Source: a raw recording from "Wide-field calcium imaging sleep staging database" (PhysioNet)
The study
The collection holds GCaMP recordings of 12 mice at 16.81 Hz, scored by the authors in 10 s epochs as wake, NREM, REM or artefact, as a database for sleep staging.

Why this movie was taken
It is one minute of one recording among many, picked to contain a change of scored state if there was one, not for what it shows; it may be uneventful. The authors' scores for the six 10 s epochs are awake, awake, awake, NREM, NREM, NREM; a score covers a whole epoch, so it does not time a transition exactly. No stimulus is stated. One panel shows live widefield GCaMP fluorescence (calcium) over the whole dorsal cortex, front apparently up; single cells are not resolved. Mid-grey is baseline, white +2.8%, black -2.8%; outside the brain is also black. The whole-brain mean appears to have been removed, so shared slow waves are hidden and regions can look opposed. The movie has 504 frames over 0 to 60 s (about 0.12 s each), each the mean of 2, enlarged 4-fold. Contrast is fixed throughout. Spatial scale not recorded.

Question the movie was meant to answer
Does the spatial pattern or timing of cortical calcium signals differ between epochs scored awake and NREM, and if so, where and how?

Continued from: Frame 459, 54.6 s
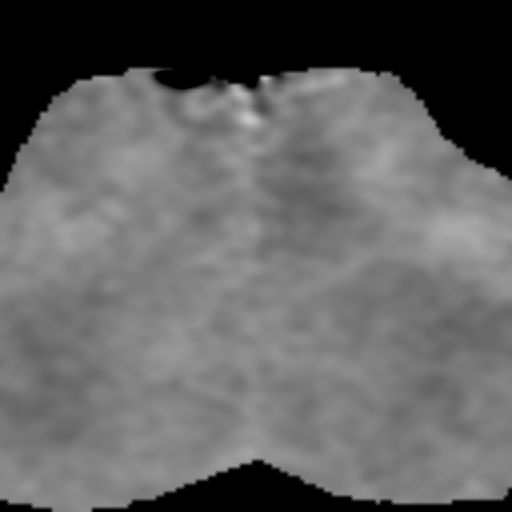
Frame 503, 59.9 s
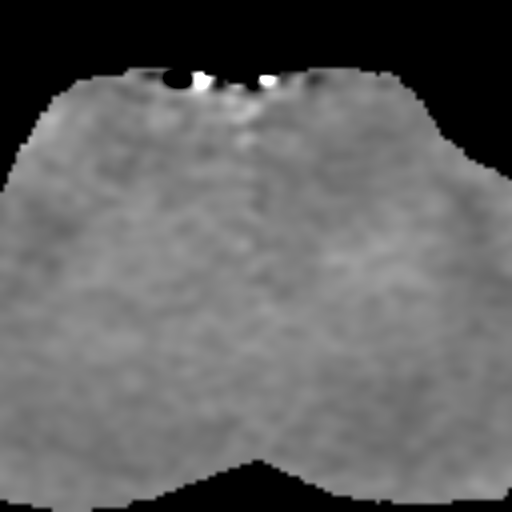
Posterior cortex, probably parietal and visual, rises on both sides three times in NREM-scored time before the cortex settles. The lateral somatosensory rise fades by 55.5 s. At 56.4, 56.9 and 57.3–57.4 s posterior cortex is raised while frontal and anterolateral cortex is low, strongest at 56.9 s, with a small medial motor patch in one hemisphere near 56.3 s. Spacing of about 0.5 s would fit a short delta-range run, though the rises are modest. Paired parietal lows are clear at 57.7–57.9 s, and by 58.1 s sensorimotor cortex near the midline is raised on both sides just in front of them. This rise lies further back than the motor bursts, so it is probably a different, midline sensorimotor circuit. By 59.9 s only weak differences remain, including a faint, probably somatosensory, rise in one hemisphere.

The superior sagittal sinus darkens at 56.3–56.4 s, then brightens at 57.5–57.6 s and again near 59.6 s. It darkens less at the larger posterior event of 56.9 s, so blood volume or motion is the likelier cause.

Across the minute, repeated posterior and medial motor events are commoner in NREM-scored time, but similar posterior events began before 30 s, so sleep may favour them without being required.

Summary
The cortex works as linked thalamocortical and callosal networks. From other work, neuromodulators keep them desynchronised in wake, and slow waves appear as that drive falls. GCaMP reports pooled calcium here, relative to the removed whole-brain mean.

From 0 to about 23 s, scored awake, regional differences were mostly weak. One medial frontal area stayed low in one hemisphere until about 16 s and waned by 22 s, a front-low contrast appeared at 6.8 s, and medial sensorimotor cortex burst on both sides at 19.3 s. Visual cortex then rose on both sides at 27.4 and 29.3 s, before the first NREM-scored epoch. A sensorimotor low moved forward into frontal cortex at 30.2–30.8 s, and a similar shift followed at 52.2–52.7 s. These are the best candidates for travelling quiet phases, but travel is unproven.

In NREM-scored time, matched posterior-high, anterolateral-low maps appeared at 38.6–39.8, 51.1 and 56.4–57.4 s. Visual cortex burst at 47.6–47.7 and 48.2 s. Medial motor cortex burst at 46.3, 49.7, 50.3, 50.7 and 51.4 s. Quiet maps intervened (36.7 s), and the movie ended weakly patterned at 59.9 s.

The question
The movie answers it partly. No map is specific to NREM: posterior-high events occurred in wake-scored time at 27.4–29.3 s, a strong sensorimotor event at 19.3 s, and NREM-scored time included near-even maps (36.7, 59.9 s). Frequency differs more. Posterior cortex exceeded anterolateral cortex by over 0.6% six times in the 30 s scored awake, four of them in the last 10 s, and 18 times in the 30 s scored NREM. Timing differs modestly: the fast (1.5–4 Hz) posterior-anterolateral see-saw was about a third larger in NREM-scored time, although the first NREM epoch was no larger than wake and the rise came after 40 s. Three other recordings from the collection, two from this mouse and one from another, also had a larger see-saw in NREM, by about 1.2–1.6 times, while their overall regional contrast did not rise consistently. Intervals of 0.4–0.7 s are delta-range but irregular. Mean removal hides shared waves, and epochs overlap, so this is a tendency, not a marker.

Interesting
1. Visual cortex burst twice in the last 3 s before the first NREM-scored epoch. This could be local sleep onset, or a waking response to light or eye movement. Low to moderate confidence. Align many transitions to EEG, EMG and pupil recordings, in darkness.

2. The superior sagittal sinus was steadily dark in wake-scored time, about 1% below baseline at the front, reversed at 30 s, then swung widely, with bright phases near 31, 36, 41, 50 and 53 s. The changes were largest at the front, and at 39 s it flipped within a frame or two, so it does not simply mirror a hidden calcium mean. Larger slow blood-volume oscillations are known in NREM [PMC7758068], but mean blood volume rises then, and other recordings of this mouse lacked this reversal at sleep onset. High confidence in the change, low in its cause. Compare with haemoglobin reflectance, motion tracking and a calcium-insensitive fluorophore.

3. Medial motor cortex fired four bursts in the same place in under 2 s (49.7–51.4 s), more strongly in one hemisphere, above paired medial somatosensory-parietal lows for much of the run. This suggests a local delta-range rhythm in one motor circuit with a weaker opposite partner. High confidence in recurrence, low in mechanism. Neither hemisphere led consistently across the minute, so record units in both and silence callosal input to test recruitment.

